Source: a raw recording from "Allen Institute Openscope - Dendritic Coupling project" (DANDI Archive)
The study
Awake head-fixed mice, free to run on a wheel, are habituated to Gabor-patch sequences and natural movies whose patterns are violated in later sessions, while two depths of a visual cortical area are imaged at once with a dual-beam two-photon mesoscope.

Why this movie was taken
It is one of many recordings collected to compare apical dendrites with cell bodies; this excerpt was not chosen for what it shows. Female mouse 655580 (Rbp4-Cre;Camk2a-tTA;Ai93, 110 days), lateromedial visual area. Layer 5 pyramidal neurons express GCaMP6f (brighter when calcium rises with activity). Left: nominal depth 16 µm, aimed at apical dendrites. Right: 355 µm, aimed at cell bodies. Bright cells can ghost at the same spot in the other panel. Gabor sequences ('rotate' block: four 0.3 s images, then 0.3 s blank, every 1.5 s) run throughout; surprise sequences at 7.9-12.1 s and 30.4-36.1 s. Recorded running is 0-2 cm/s. The 50.12 s clip has 160 frames, about 0.32 s each (three raw frames averaged from 9.5 Hz), so single images are barely resolved. Motion-corrected and denoised by the authors; contrast fixed but separate per panel, gamma 0.7. Scale not recorded; orientation may be rotated or mirrored.

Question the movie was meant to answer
How does activity in the dendritic and somatic planes vary during regular and pattern-violating sequences, and is activity in the two planes related?

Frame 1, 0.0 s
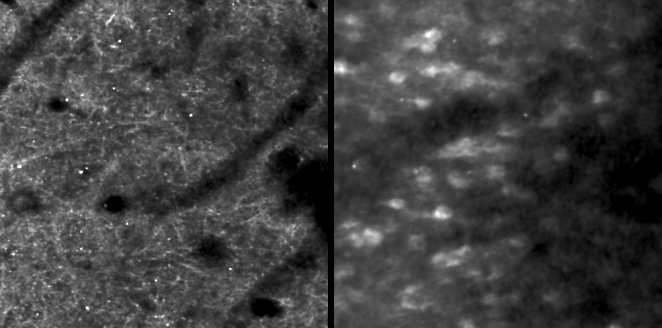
Two levels of the same layer 5 pyramidal population are being watched here. Deep somata integrate input and fire, while their apical tufts branch in layer 1, where, in other work, feedback from higher areas and thalamus arrives. Back-propagating spikes can carry somatic activity up to the tuft, and dendritic calcium spikes can drive the soma to burst. In V1, almost all tuft events have a somatic partner, but about 40% of somatic events fade before reaching the distal tuft (PMC6974354). GCaMP6f reports calcium in both, so the experiment can ask whether a violated Gabor sequence engages tufts, somata or both. The planes alone do not show which tuft belongs to which soma.

At the start, regular sequences are running and the mouse is moving slowly, averaging 2 cm/s over the first 2.5 s. Near the pia, the tufts form a dense mesh of thin processes, broken by dark blood vessels that lack indicator. In the deep plane, scattered somata stand out from blurred neuropil, a few with dimmer centres, as expected when GCaMP stays out of the nucleus. The broad dark areas there are probably shadows of overlying vessels rather than silent cortex. Sharp deep specks match bright superficial puncta in position, so they are probably ghosts. Some somata are brighter, but one frame cannot separate recent firing from high expression; changes over time must do that.

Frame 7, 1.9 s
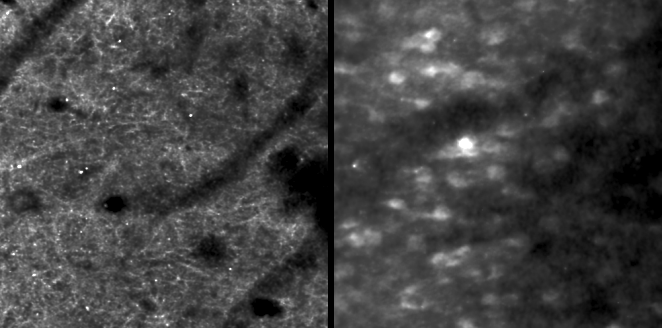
Individual layer 5 neurons are firing sparsely and at different times. In a tight cluster of somata beside the shadowed band, calcium climbs from 0.9 s in a cell at the lower edge and peaks strongly at 1.3 s, with a smaller rise in the cell just below the cluster. A round soma immediately above then builds over about three frames and flares far beyond its surroundings at 1.9 s. The offset suggests two adjacent cells active in turn, though overlapping, blurred somata make this uncertain. The flares probably reflect bursts of spikes, since GCaMP6f sums closely spaced spikes.

Other somata are recovering: the cell at the plane's edge, a lower soma with a lateral process and a large lower soma all dim, fastest within the first third of a second. Part of their initial brightness was therefore recent activity, not just high expression, and they dim as calcium is cleared and the indicator unbinds.

The background of both planes brightens slightly up to 1.6-1.9 s, and a few superficial pieces near the mesh edges are brighter at 1.9 s, but no tuft branch flares as these somata do. That does not rule out coupling, because an active cell's tuft may be faint or outside this plane. The mouse was moving slowly and sequences were still regular, so surprise is not needed.

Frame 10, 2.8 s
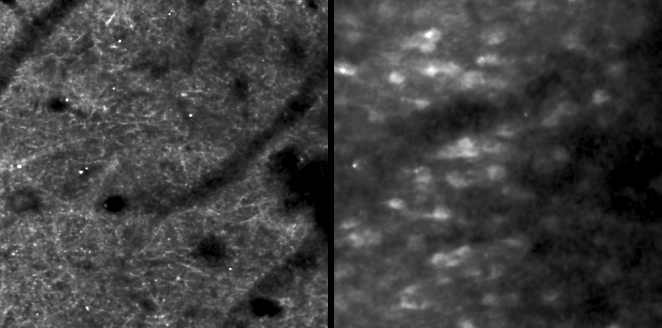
Activity has moved to other layer 5 somata while the burst near the shadowed band ends. The flaring soma still keeps most of its excess signal at 2.2 s, has lost more than half by 2.5 s and is down to about a quarter by 2.8 s. A fall within a second suggests a brief burst followed by calcium clearance and indicator unbinding, rather than sustained firing.

Two other somata then become active on the far side of the shadowed band. One that was barely distinguishable from neuropil emerges by 2.5 s and is stronger at 2.8 s, so its calcium probably rises over more than one frame. The cell at the plane's edge, which faded in the first second, jumps at 2.8 s: it is firing again, so its early brightness was probably a previous event. Two events cannot show whether it follows the 1.5 s sequence.

The slight background brightening of both planes has also faded by 2.5 s. The tuft mesh shows no branch flare accompanying either onset.

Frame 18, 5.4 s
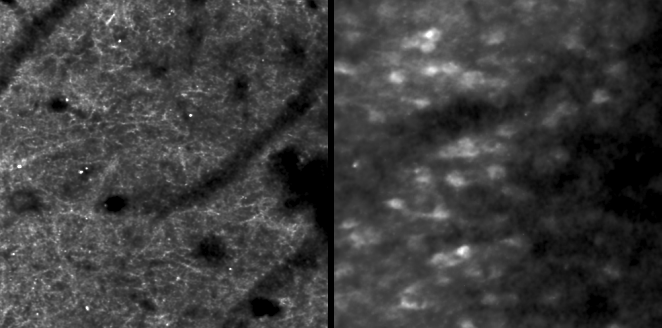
Activity keeps passing between individual layer 5 somata. The edge cell strengthens to 3.2 s and is mostly recovered by 3.8 s, while the soma that emerged with it is already fading at 3.2 s, so their bursts overlapped without being locked together. A soma in the lowest group flashes at 3.2 s, recovers, and brightens more strongly at 5.0 s. That spacing is near the 1.5 s sequence period, but two events sampled this coarsely cannot establish visual locking.

At 4.1 s the shadowed cluster rises modestly, and at the same moment the tuft mesh brightens faintly as a whole, with a small branch patch and a few other pieces standing out in the lower mesh. All are fading by 4.7 s. A weak input shared by many cells, perhaps visual, would fit this better than one cell's tuft, but the coincidence does not identify it.

By 5.0 s several lower somata rise together: one member of the lower pair, which strengthens further by 5.4 s while its partner changes much less, and others toward the plane's lower edge. Adjacent cells in this pair are being driven differently. The cell below the shadowed cluster also becomes brighter at 5.4 s.

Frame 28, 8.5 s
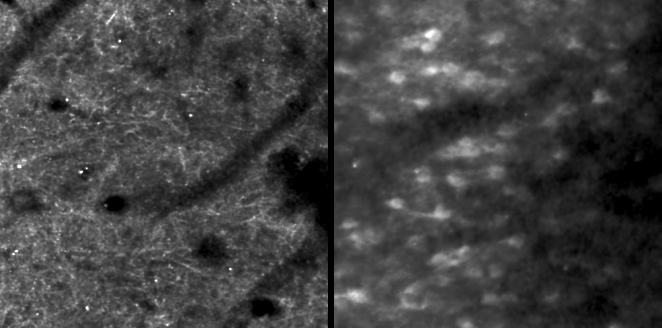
One layer 5 soma dominates this interval. The cell below the shadowed cluster, only modestly brighter at 5.4 s, flares by 5.7 s and peaks far above its neighbours at 6.0 s, so the earlier rise was the start of a stronger burst. It remains bright at 6.3 s, falls to about a quarter of its peak by 6.9 s, rises again to nearly half the peak at 7.6 s and is dimming at 7.9 s. The second, smaller rise probably reflects fewer spikes. The active member of the lower pair has meanwhile faded by 6.0 s, with no matching flare in its partner.

Both events precede the surprise sequences. A previously inconspicuous soma near the plane's lower corner begins to brighten at 8.2 s, about 0.3 s into them, and is bright at 8.5 s. One onset, in a population already firing sporadically, cannot be attributed to surprise, and the violating image may not yet have appeared.

No tuft branch flares even during the large somatic burst. In V1, many somatic events fade before the distal tuft, especially smaller ones (PMC6974354), and a sparse signal in that cell's own tuft could be outside this thin section.

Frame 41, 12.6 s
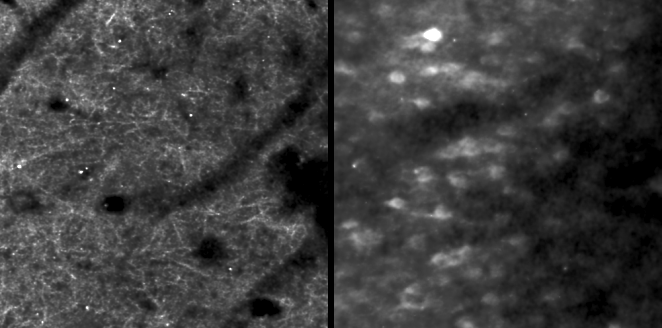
Two layer 5 somata burst late in the surprise block while most of their neighbours stay near baseline. The upper soma, only moderately bright through 11.0 s, floods with calcium by 11.3 s, along with a short process that appears to belong to it; the soma touching it barely changes. By 12.6 s the process has largely faded and the soma is still bright but shrinking in apparent extent. Thin processes usually clear calcium faster, though display saturation hides the soma's true peak and decay.

The cell below the shadowed cluster rises at 11.3 s, peaks strongly at 11.7 s and falls by 12.0 s, so it fires a second large burst alongside the upper soma. The corner soma active at 8.5 s has mostly faded by 9.1 s. Neither large burst occurs in most of the surprise block, so neither is a reliable response to each violation. A faint background rise in both planes near 10.7 s is no larger than those during regular sequences.

At 12.0 s several separate apical pieces brighten together: two near the lower corner of the superficial plane, one at its edge and a short process below the oblique vessel. They are largely gone by 12.6 s. Their shared timing suggests one tuft or shared input; they follow the somatic onsets by 0.3-0.7 s, too late to be simple back-propagation from those onsets.

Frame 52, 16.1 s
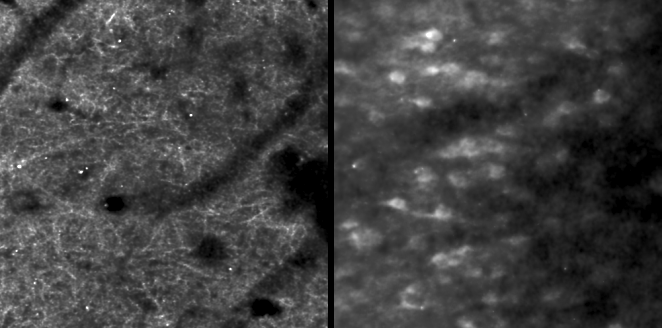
The same scattered apical branches fire again, more strongly. The pieces near the lower corner of the superficial plane and the short branch below the oblique vessel, which brightened together at 12.0 s, begin to rise at 13.5 s, peak at 13.9 s with a further segment across the vessel, and are mostly dim by 14.5 s. Two joint activations of the same separated pieces make one tuft, sharing a dendritic calcium spike or back-propagated burst, more likely than unrelated dendrites; in V1, branches of one layer 5 tuft are highly correlated (PMC6974354). Their connections are still not visible.

In the deep plane, a soma joined visually to its neighbour by a thin process bursts at 13.2 s and has largely recovered by 13.9 s. Back-propagation takes milliseconds, so that burst does not readily explain the later tuft peak. A patch at the deep plane's edge, probably a soma, rises with the branches at 13.9 s and stays bright to 14.2 s. It is the better candidate partner, although it showed no clear burst during the weaker branch event at 12.0 s.

The upper soma decays over seconds, and both planes are quieter after 14.5 s. Regular sequences had resumed, so ongoing surprise is not required.

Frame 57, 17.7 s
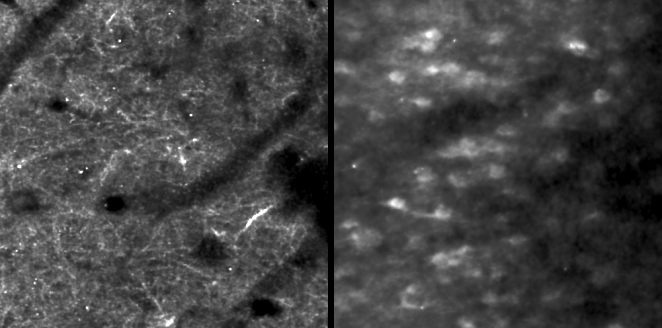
An extended apical arbor becomes strongly active here, in a larger tuft event than the one at 13.9 s. Pieces on both sides of the oblique vessel, and one at the plane's lower edge, begin to brighten at 17.3 s. By 17.7 s a branch below the vessel flares, together with short segments beside the nearby round vessel and a branching set of processes across the oblique vessel that spreads over much of the mesh. Such near-synchronous branches suit one tuft weaving through the thin optical section and sharing a dendritic calcium spike or back-propagated burst, though several co-active tufts remain possible. The wider mesh and the deep neuropil also brighten faintly, so the event rides on a weak rise in population activity.

In the deep plane, one of the two somata linked by a process bursts, peaking at 16.7 s and well below its peak by 17.7 s; its partner stays steady. No large tuft event accompanies that peak. A different soma, beyond the shadowed band, begins to rise at 17.3 s and flares at 17.7 s with the dendrites, making it a candidate partner, but one coincidence cannot establish a shared cell. Sequences are regular, so surprise is not required.

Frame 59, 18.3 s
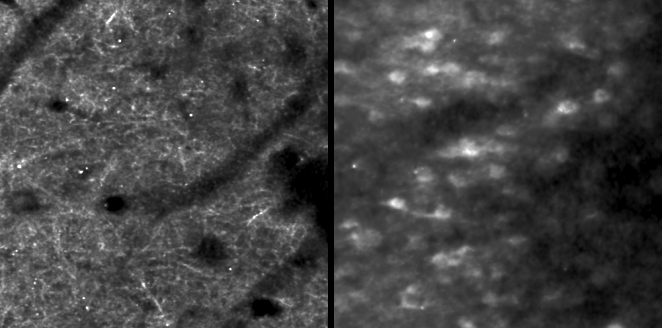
The arbor's calcium event fades unevenly while a weak, widespread rise peaks in both planes. At 18.0 s the segments beside the round vessel and some near the oblique vessel have lost about half or more of their excess, as has the process at the plane's lower edge. The main branch remains bright, and several processes on the far side of the oblique vessel are at their strongest. By 18.3 s all are dimmer, and the main branch has shrunk to a thin line. Staggered peaks could mean different calcium loads within one tuft, or a second tuft joining.

The background of both mesh and deep neuropil is at its brightest so far at 18.0 s, suggesting a transient increase in activity across many cells, although signal leaking between the planes could exaggerate the match.

The soma that flared with the arbor fades over the same frames. This modestly supports a pairing, though similar GCaMP6f kinetics would make unrelated cells decay alike. Firing meanwhile passes to others: one in the shadowed cluster rises from 18.0 s, and another near the band's far end jumps at 18.3 s. Several short tuft segments, separate from the main branch, brighten at 18.3 s with them, so these bursts may have their own tuft partners.

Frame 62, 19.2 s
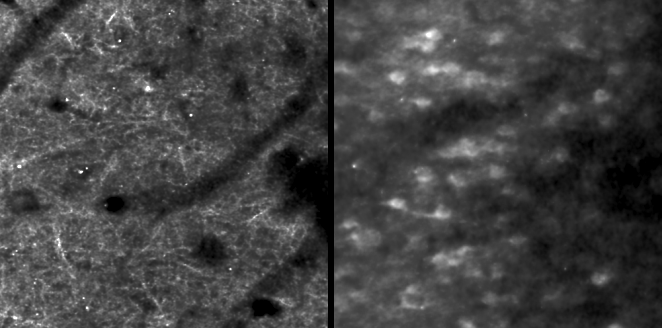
A different set of apical dendrites becomes active as the previous somatic bursts end. Near the vessel at the superficial plane's upper corner, several short, curved segments brighten at 19.2 s. So do a long thin process on the opposite side of the mesh, below the oblique vessel's level, and processes at the plane's lower edge. A compact patch farther in is already rising at 18.9 s and peaks with them. These pieces are widely separated, so they may belong to one broad tuft or to several tufts sharing input; none belongs to the main branch of the previous event.

In the deep plane, the shadowed-cluster soma and the one near the band's far end lose most of their excess signal by 18.9 s, suggesting short bursts. A faint soma in the lower part of the deep shadow, not previously seen active, is barely detectable at 18.9 s and clearly brighter at 19.2 s. It lies far across the plane from the lower-corner soma that fired at 8.5 s. Its rise follows the same course as the compact patch, making it a candidate partner, though one event cannot show a shared cell. Sequences remain regular.

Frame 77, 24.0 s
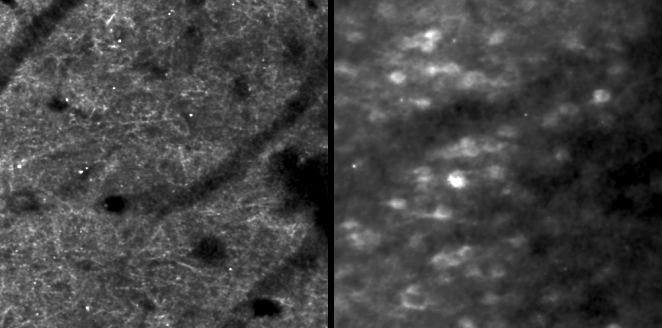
The apical tuft event ends and dendrites go quiet, while somatic firing continues a cell or two at a time. By 19.5-20.2 s the curved segments near the upper vessel, the long thin process and the compact patch have lost their excess signal, and so has the deep-shadow soma that rose with them. The shared ending keeps that soma a candidate partner, though similar indicator kinetics make this weak evidence.

At 20.5 s two distant somata jump together: the lower-corner cell that fired at 8.5 s and one at the margin of the deep shadow, both mostly recovered by 21.1 s. The soma with the lateral process rises modestly at 20.8 s. A cell near the plane's far edge, beyond the shadowed band, then bursts, peaking at 22.7 s. It falls quickly at first but stays partly elevated at 24.0 s, suggesting lingering calcium or further spikes.

At 24.0 s the cell below the shadowed cluster, which burst at 6.0 and 11.7 s, jumps from a small rise at 23.6 s to a very strong signal. Again no clear tuft flare accompanies it. Either its spikes evoke little calcium in layer 1, or its tuft lies outside this thin section. Sequences remain regular.

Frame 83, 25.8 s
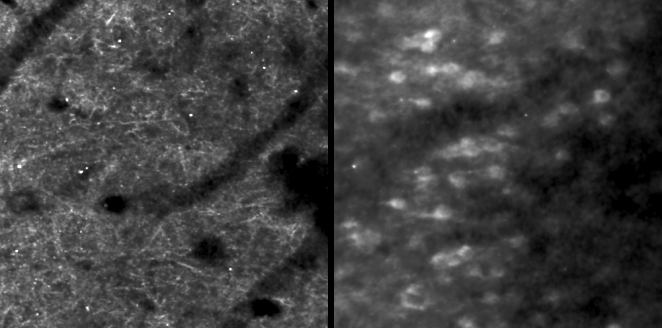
The soma that jumped at 24.0 s was probably firing a short burst: it loses about half of its excess calcium by 24.3 s and is close to its neighbours by 24.6 s, with no second rise through 25.8 s. At its 6.0 s event the same cell stayed bright for longer and rose again, so its bursts probably vary in length or spike number.

The somata then enter a quiet spell, with no new flare of comparable size. The soma with a lateral process looks slightly brighter at 24.9 s, too little to call a clear burst.

A few curved apical segments near the superficial plane's upper vessel brighten modestly at 24.6-24.9 s and fade afterwards, perhaps the branches active at 19.2 s. They become clear as the somatic burst is ending, so simple back-propagation from that cell is an unlikely cause. Local dendritic input, or a soma outside the deep plane, could explain them. No other dendrite shows a comparable flare, and sequences remain regular.

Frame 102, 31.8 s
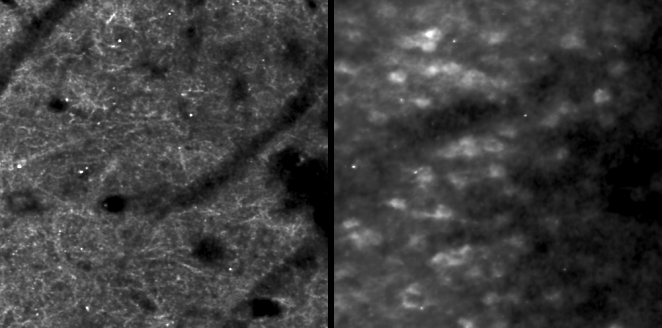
Activity passes between small groups of neurons, with several dendritic events, then wanes around the start of the surprise block. At 26.5 s one long apical dendrite beside the round lower vessel flares along much of its length, is still bright at 26.8 s and has faded by 27.1 s. A soma near the upper edge beyond the shadowed band follows the same course. It is the cell that flared with the large arbor at 17.7 s, yet that arbor stays dark now. So at least one of its two tuft matches is probably chance, or this smaller burst did not reach the earlier branches.

At 27.1 s a soma just below the cell that burst at 22.7 s flares, while deep neuropil in one corner brightens broadly without a matching superficial change. At 27.4-27.7 s the soma just above that cell bursts. One of the lower pair rises from 27.7 s and peaks at 28.0 s, and a cell at the opposite edge of the plane flares at 28.0-28.4 s. A beaded process and other separate tuft segments are bright at 27.7 and 28.0 s, so any of these cells could own them. Another few segments brighten at 29.6 s.

About 1.4 s into the surprise block, neither plane has shown an unusual response; a faint deep-plane rise at 31.2 s resembles those in regular sequences.

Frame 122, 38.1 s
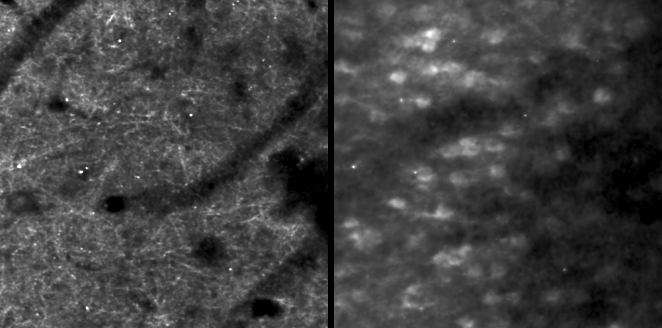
Layer 5 neurons stay unusually quiet through the rest of the surprise block and about 2 s after regular sequences resume. One member of the lower pair, the one opposite the member that fired earlier, brightens briefly at 34.3-34.7 s. Apart from it no soma shows a clear burst, and the tuft mesh shows no branch that strongly flares and recovers. In these two planes, violated sequences therefore evoke no obvious population-wide increase in calcium, either dendritic or somatic.

The background of both planes instead sinks after 31.5 s, is dimmest of the clip near 33 s and partly recovers by 38.1 s. Lower activity in many cells would produce this. A small shift in depth probably contributes, because a lower soma-like ring loses its dim centre, some superficial processes and a punctum come into view, and vessel outlines change. Those newly visible processes should not be read as activated dendrites.

Small background rises still occur about once per sequence, so visual drive has probably not stopped. The first surprise block contained large bursts, and quiet spells also occurred during regular sequences, so this lull cannot be taken as suppression by surprise.

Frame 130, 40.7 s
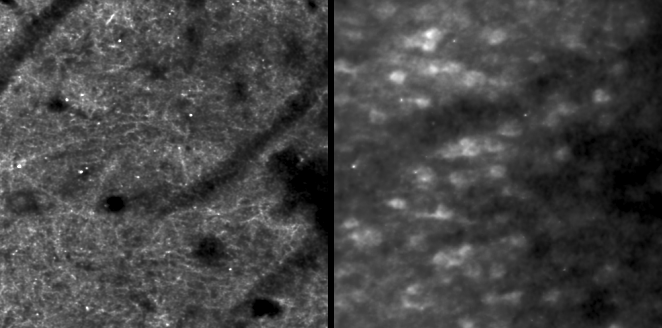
The quiet spell begins to lift, not with one cell but with a weak rise across many processes. Through 40.0 s no soma shows a strong jump and decay: the shadowed cluster, the edge cell, the soma with a lateral process and the lower pair all hold nearly steady, apart from a brief, small rise at 38.8 s in the cell near the plane's far edge. From 40.0 to 40.7 s the tuft mesh then brightens broadly, to nearly its level during the large event at 18.0 s, and the deep neuropil rises with it. No single branch stands out strongly, so this suggests small calcium increases in many dendrites rather than one tuft's spike. Signal leaking between planes could exaggerate the match.

The mouse has been still since the opening seconds, but the recording shows slight movement, averaging 1 cm/s, between 40.0 and 42.5 s. A change in arousal or movement could therefore drive the rise; visual input or a small image shift could also contribute. Because the lull outlasted the surprise block by about four seconds, violation alone is an unlikely cause of it.

A short process near the upper vessel is more distinct by 39.1 s and stays so. With slow changes in soma outlines, this probably reflects continued depth drift.

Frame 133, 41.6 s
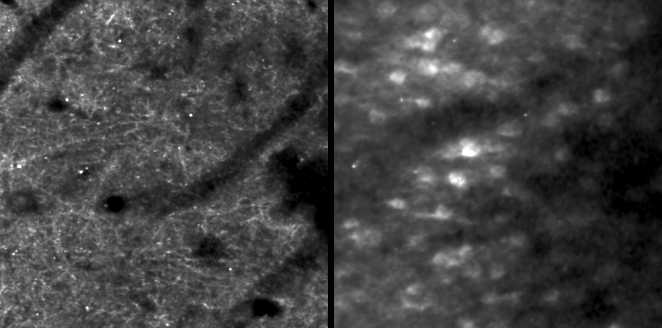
The lull gives way to a brief dendritic event, followed by firing in other layer 5 somata. At 41.0 s, as the broad mesh rise subsides, a few separate tuft pieces flare: a short segment below the oblique vessel, a compact patch beside the round lower vessel and a piece at the superficial plane's edge. They remain visible at 41.3 s and are gone or nearly so by 41.6 s. A previously inconspicuous soma at the margin of the deep shadow follows the same course. Matching onset and ending make it a candidate partner, and its different position argues against a ghost, but one event cannot prove a shared cell.

At 41.6 s, the lower member of the shadowed cluster and the cell below it jump together, probably bursting within the same third of a second; an upper soma brightens modestly. Both earlier burst separately, so shared input or chance could explain this coincidence. Only a few thin processes near the round vessel brighten with them, much less than the preceding event, so no strong tuft flare accompanies these bursts.

Sequences are regular, so surprise is not required. The slight movement recorded over these seconds makes raised arousal one possible source of shared drive.

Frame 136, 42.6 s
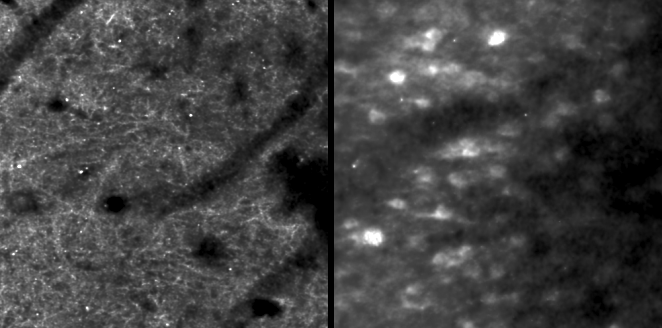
Layer 5 firing has become denser after the lull, passing through at least five somata in about a second. The two that burst together at 41.6 s are recovering: the cell below the shadowed cluster is near its neighbours by 42.2 s, while the cluster's lower member falls more gradually, perhaps because it fired more spikes. A soma beyond the shadowed band is already rising at 41.9 s, is much brighter by 42.2 s and stays so. At 42.6 s two more flare: one farther beyond the band, jumping within a frame, and a large lower soma that had begun to brighten at 42.2 s.

These staggered onsets could reflect responses to successive images, a rise in shared drive, or chance. Recent identical sequences passed without such bursts, so image content alone is an unlikely cause. The run falls within the 2.5 s in which the mouse moves slightly, averaging 1 cm/s after a long still period. In V1, locomotion increases layer 5 activity without changing somato-dendritic coupling (PMC6974354), so a brief change in state is plausible here, though one such episode cannot prove it.

The tuft mesh shows no clear branch flare matching any onset. Layer 1 calcium again fails to follow somatic bursting in an obvious way, though these cells' tufts may lie outside the section.

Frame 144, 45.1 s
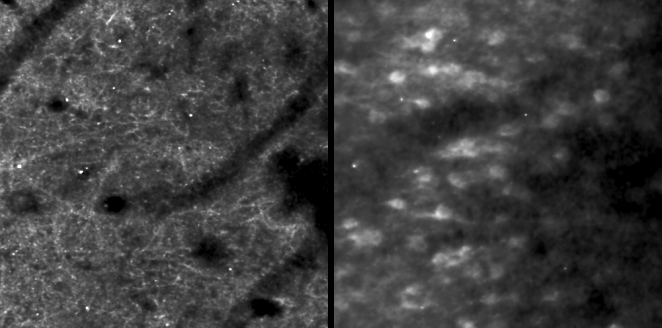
The dense run of layer 5 firing ends, and the somata settle toward baseline one by one at different rates. The large lower soma is still well above baseline at 42.9 s and fades over the following second. The soma farther beyond the shadowed band stays bright through 42.9 s and is close to its neighbours by 43.5 s. The other active soma beyond the band fades more gradually, remaining elevated through 43.8 s. It may have fired longer or bound more calcium, although display saturation hides its peak.

New events join before the run closes. Part of the shadowed cluster, on the side away from its earlier lower-edge activity, flashes at 42.9 s. A soma near the far edge is bright at 42.9-43.2 s, and one in the lower group peaks at 43.2 s. The cluster cell then bursts again, more strongly, at 44.4 s and is mostly recovered by 45.1 s. Its two flashes are 1.5 s apart, one sequence length, but two events cannot establish visual locking.

In the mesh, a curved process above the round dark vessel brightens modestly at 42.9-43.2 s; several somata share that timing, so none is singled out. Otherwise the tufts stay quiet. Activity subsides after 44.7 s though regular sequences continue, so the higher firing was transient.

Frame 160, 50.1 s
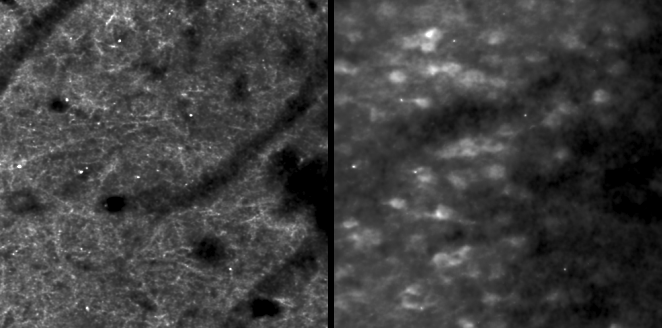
One layer 5 soma breaks an otherwise quiet stretch. The cell with a lateral process, which rises slightly at 45.7 s and returns to baseline by 46.3 s, starts to brighten at 48.2 s, flares at 48.5 s and is almost fully recovered by 49.2 s, suggesting a brief burst followed by rapid calcium clearance. Its neighbours change little. Another soma near the plane's lower edge rises modestly at 46.6-46.9 s. Sequences are regular, so the burst again requires no surprise.

A compact superficial patch beside the round lower vessel is already near its peak at 48.2 s, still bright at 48.5 s and nearly gone by 48.8 s, making it a candidate branch of the same cell. The patch appears to lead the soma by up to one frame. That could mean a dendritic event preceding the burst, but sampling this coarse cannot order them securely. It lies apart from the patch that brightened at 41.0 s. Two other small superficial pieces brighten at 47.6-47.9 s with no obvious somatic burst.

A new punctum and sharper processes near the pia persist to 50.1 s, more like depth drift than activity. Individual cells and branches remain sparsely active to the end, and a few coincidences are compatible with coupling without proving it.

